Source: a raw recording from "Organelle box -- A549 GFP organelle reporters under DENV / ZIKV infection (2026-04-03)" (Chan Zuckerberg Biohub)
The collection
Live A549 human lung adenocarcinoma cells, each well carrying one GFP-tagged organelle marker, were filmed every 6 h on a spinning-disk confocal, with Dengue virus, with Zika virus, or uninfected (two replicate wells). The collection allows organelles to be compared across these conditions over time.

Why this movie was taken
It is one of 18 uninfected control fields for the LAMP1 marker, from well B1. No virus was added. Left panel: GFP-tagged LAMP1, a lysosome marker, as a maximum projection that may not span the whole cell depth, shown in grey with gamma 0.7; the brightest parts can saturate. Right panel: label-free phase of the same field, one plane. Scale 0.352 µm per pixel. There are only 4 frames, at 0, 6, 12 and 18 h after the first, so cells can move, divide or detach unseen between frames. Time 0 is the start of filming, a few hours after virus was added to the infected wells. Bleaching, drift and focus are uncorrected. Fields of one well may overlap and are not independent replicates. The field was not chosen for any event and may be uneventful.

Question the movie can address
Without virus, what do the LAMP1 signal's distribution and brightness, and the cells' shape, number and position, do over 18 h, if they change at all?

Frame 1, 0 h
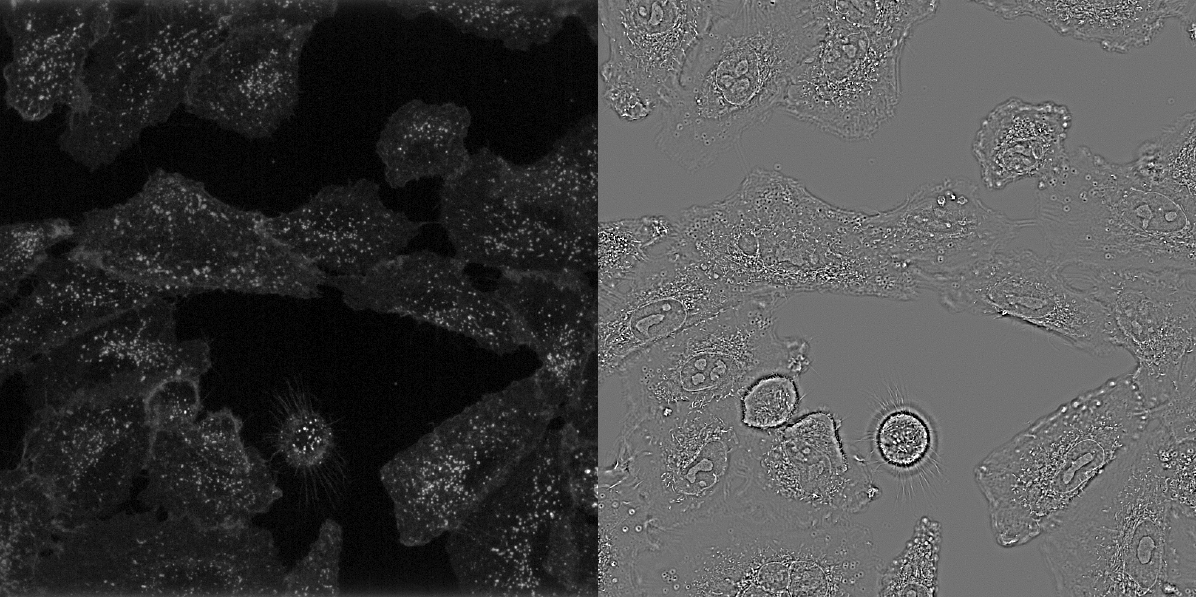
These A549 cells carry GFP on LAMP1, a membrane glycoprotein that lines late endosomes and lysosomes. Lysosomes digest endocytosed and autophagic cargo. In other work, kinesins carry them outward along microtubules and dynein draws them toward the nucleus, with starvation favouring the perinuclear position (PMC4893818). With no virus added, this field gives the baseline against which infection-driven changes in lysosome number, position or brightness can be judged.

At the start, lysosomes form many discrete LAMP1 puncta in most cells, which are well spread with clear nuclei and nucleoli in phase. Some cells scatter them almost to their margins, while others gather them near the nucleus, so lysosome positioning already varies between neighbours. One granular cell, cut by the right edge of the field, holds a few unusually large, bright puncta. A fainter LAMP1 haze outlines cell bodies and edges, probably a surface pool, since in other cells most new LAMP1 passes through the plasma membrane before reaching lysosomes (PMC13193097).

The cells form loosely joined groups covering about 70% of the substrate, leaving room to migrate and divide. One isolated cell has rounded up to about 19 µm, keeping LAMP1-positive retraction fibres where it was once spread; this suggests mitosis, though no chromosomes are marked and detachment remains possible. Its puncta look brighter, probably in part because rounding stacks more lysosomes into the projection. A second rounded cell touches a half-spread neighbour with a similarly raised edge; they could be recent daughters or chance neighbours.

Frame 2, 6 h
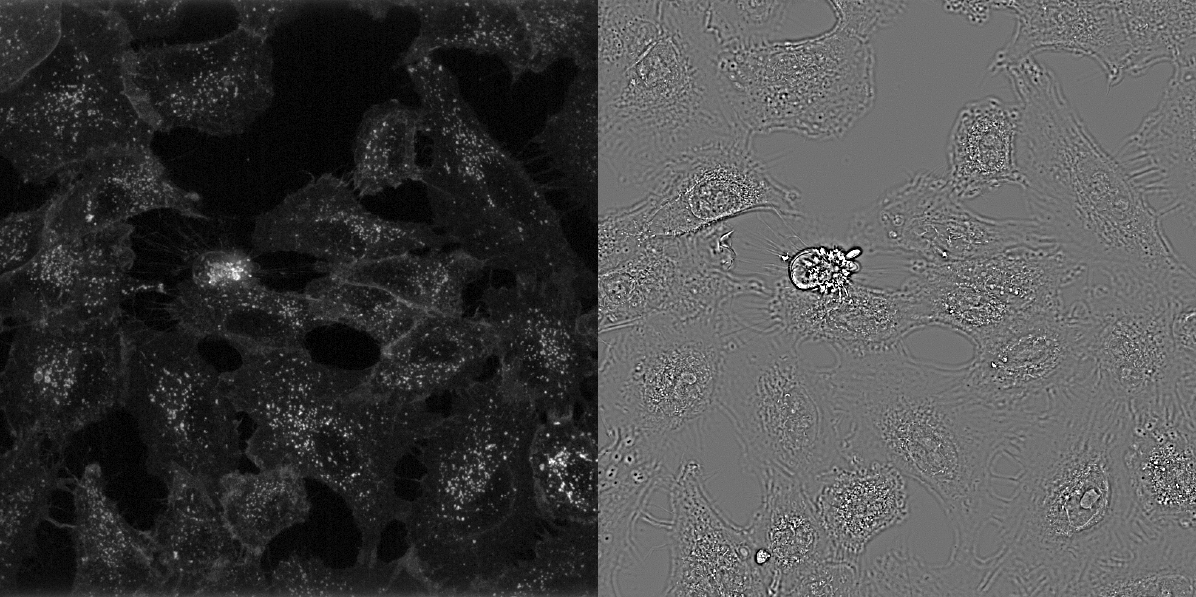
The uninfected cells have migrated and spread into the open substrate, so about 85% of the large central gap of 0 h is now covered by thin, flat cells, with small holes left between neighbours. Other openings have appeared or remain, above all toward the top, and total cover has risen from about 70% to 81%. Roughly as many nuclei are in view as at 0 h, so spreading and movement account for most of the gain; six hours is too long to trace individual cells or exclude division. Fine LAMP1-outlined fibres suggest active adhesion and retraction. Neither rounded cell remains where it was; each may have divided, respread or detached, so mitosis stays unproven.

Lysosomes remain discrete puncta and lie somewhat closer to nuclei. Their median distance to the nearest nucleus falls from about 0.86 to 0.75 of that for the cell area as a whole, probably because lamellae extend faster than lysosomes are carried outward. Neighbours still differ widely.

One cell has contracted into a knobbly, blebbing body with fibres attached and LAMP1 packed into a bright mass. Apoptosis is likely, though blebbing late in division is possible; compaction alone would brighten the projection. At the right edge, a granular cell carries unusually large, bright puncta. A similar cell was partly visible there at 0 h, so this is probably one persistently unusual cell, showing that such heterogeneity exists without virus.

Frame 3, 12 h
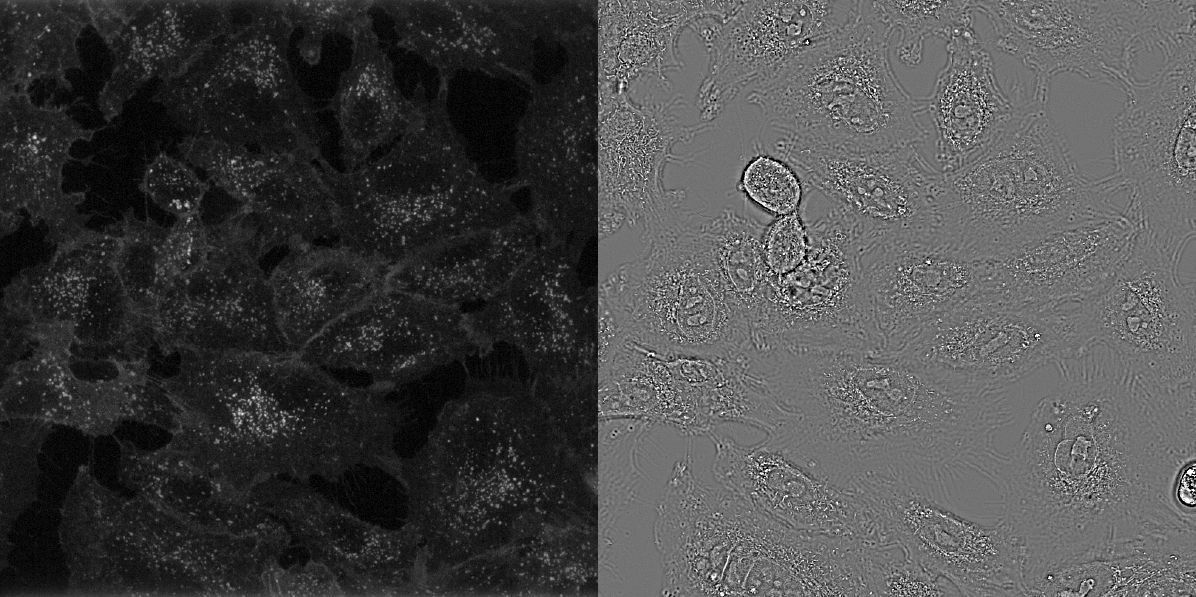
The uninfected cells keep migrating and spreading, and cover about 88% of the field. They now occupy much of the upper gap that was open at 6 h, while new openings at the upper left, among the cells right of centre and below show that the layer is rearranging rather than simply closing.

Two compact cells meet at a narrow junction. One has a tight LAMP1 cluster at the pole facing it, and in the other a string of puncta runs back from it. They are probably daughters late in cytokinesis: in dividing HeLa cells, endolysosomes have been seen near the intercellular bridge (PMC8781846). With no chromosome or midbody marker, two unrelated neighbours remain possible.

The bright blebbing body is gone. The lower compact cell and a flat, coarsely textured cell now occupy about its place, so detachment after death or respreading would both fit and apoptosis remains unproven. The large-puncta cell is no longer evident at the edge either; a small rounded body there shows no matching LAMP1 brightness and may be dead or lie outside the projection.

Elsewhere, lysosomes remain discrete and many are perinuclear, with no field-wide swelling or collapse. Puncta stand about a quarter to a third lower above their surroundings than at 0 h, while the LAMP1 haze holds steady. Simple uniform bleaching should dim both, so slight blur, smaller lysosomes or less LAMP1 per lysosome are also possible.

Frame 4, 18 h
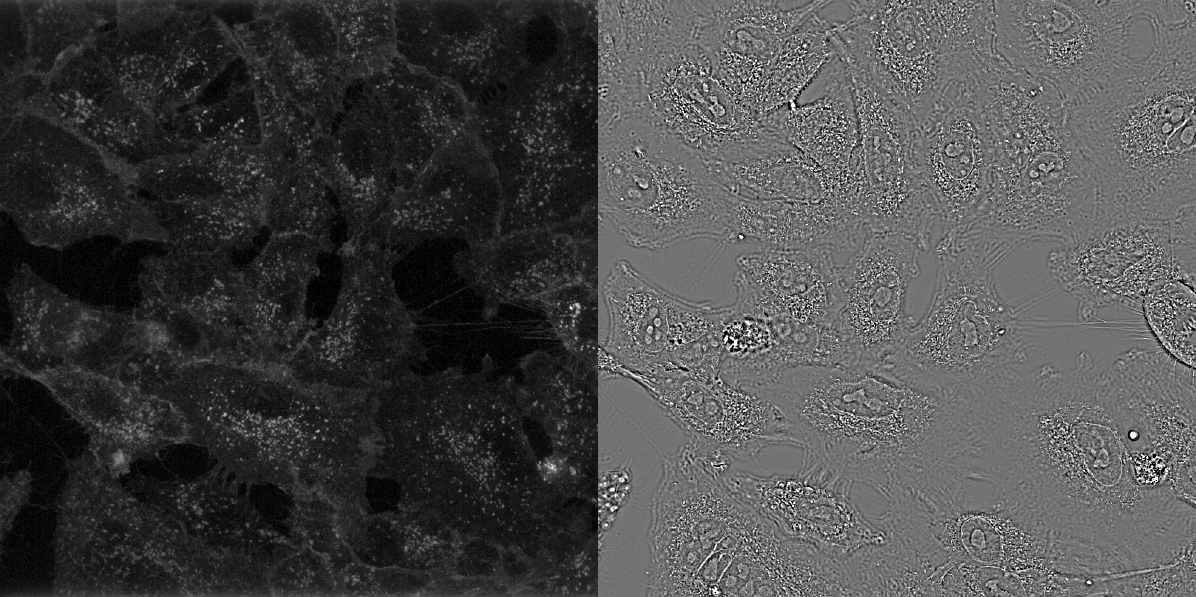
The uninfected cells are still rearranging their layer. They have closed most of the upper-left and upper-right gaps of 12 h and packed more tightly above, while the opening at the left has enlarged and new ones have appeared around centre, the largest to its right. Total cover, about 90%, has barely changed. The compact pair is gone, and flat cells with clear nuclei occupy the area. That fits daughters respreading after cytokinesis, but I can't identify them.

At the right edge, a cell has drawn in and thickened, leaving long, straight LAMP1-outlined fibres across the substrate it probably retreated from. It is still about 32 µm across as judged from its visible curve and keeps a tight LAMP1 cluster, so it is only partly rounded; retraction during migration, early mitotic rounding and detachment are all possible.

Dark, granular bodies lie on or within flat cells. One near the right edge is rich in LAMP1 puncta; one at centre-left carries a diffuse LAMP1 signal about twice that around it, with few puncta. They may be dying cells or remnants taken up by neighbours. Another coarse, vacuolated body at the left edge has little LAMP1.

A large cell below centre, probably the same one as at 12 h, has loosened its lysosome cluster into a broader arc beside the nucleus. Across the field, too, puncta are no closer to nuclei than at 0 h, so the tighter positioning of 6 and 12 h has relaxed. Puncta remain discrete, without field-wide swelling or collapse. Their peaks stand nearly 40% lower above their surroundings than at 0 h while the haze is unchanged; slight broadening suggests that blur contributes.

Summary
LAMP1 lines late endosomes and lysosomes, which digest endocytosed and autophagic cargo; in other work, microtubule motors set their position. Here, uninfected A549 cells kept a population of discrete lysosomes while the cell layer remodelled around them.

At 0 h, cells bordered wide open substrate, many scattered puncta almost to their margins, and one edge cell held unusually large, bright puncta. By 6 h, spreading and migration had covered most of the central gap, and lysosomes lay somewhat closer to nuclei. One cell was contracted and blebbing, and a large-puncta cell, probably the same one, was still at the edge. At 12 h, the layer was still rearranging, and two compact cells met at a narrow junction with LAMP1 puncta gathered toward it, probably late cytokinesis. By 18 h, the upper region was more crowded while gaps had opened elsewhere, lysosome positions had relaxed, a cell at the right edge had drawn in, and dark, granular bodies lay on or within flat cells. Division and death are likely, but neither was followed to its outcome.

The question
The movie answers this partly. Distribution changed slightly and not lastingly: the median distance of puncta from the nearest nucleus, relative to that of the whole cell area, was about 0.86, 0.75, 0.81 and 0.89 at 0, 6, 12 and 18 h, with wide variation between cells and no field-wide swelling or collapse. Punctum peaks fell by nearly 40% over 18 h, but LAMP1 signal per covered area, dominated by the haze, stayed within about 15% of its starting level. Puncta also dimmed in three other uninfected fields from two wells, so this is not peculiar to this field. Uniform bleaching alone fits poorly; blur, smaller lysosomes or less LAMP1 per lysosome remain possible. Most cells stayed flat, with a few rounded or contracted. Cover rose from about 70% to 81, 88 and 90%, while nuclei in view went only from about 24 to 27, so spreading and movement contributed most; division cannot be separated from migration into view.

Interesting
1. Lysosomes drew slightly toward nuclei as cells first covered the substrate, then relaxed by 18 h. Lamella growth outrunning lysosome transport might do this; progressive nutrient depletion would predict continued gathering. Puncta clustering rose and fell likewise here but showed no matching pattern in three other control fields, so I have low confidence that it is general. Measure puncta-to-nucleus distance across all control fields, varying seeding density and refreshing medium.

2. Puncta lost contrast while the LAMP1 haze held steady, in all four control fields measured. The haze might be replenished by new synthesis while lysosomal GFP bleaches, or focus may have softened; lysosomal LAMP1 might also fall as cells crowd. I am confident of the dimming, not of its cause. Compare with wells imaged only at 0 and 18 h, refocus with z-stacks, and stain endogenous LAMP1.

3. LAMP1 marks retraction fibres around the rounded cell at 0 h and beside the retracting cell at 18 h. A plasma-membrane pool, perhaps raised by tagged-protein expression, could explain this. The labelling is clear, its source uncertain. Stain unpermeabilised cells for the LAMP1 luminal domain, and compare with untagged cells.

4. At 18 h, one granular body near the right edge is rich in LAMP1 puncta, while one at centre-left has mostly diffuse signal. They could be dying cells, or engulfed remnants at different stages of phagosome maturation. I have low confidence, because neither is shown to be internal. Test with z-stacks, annexin V, a pH-sensitive dye and imaging every few minutes.

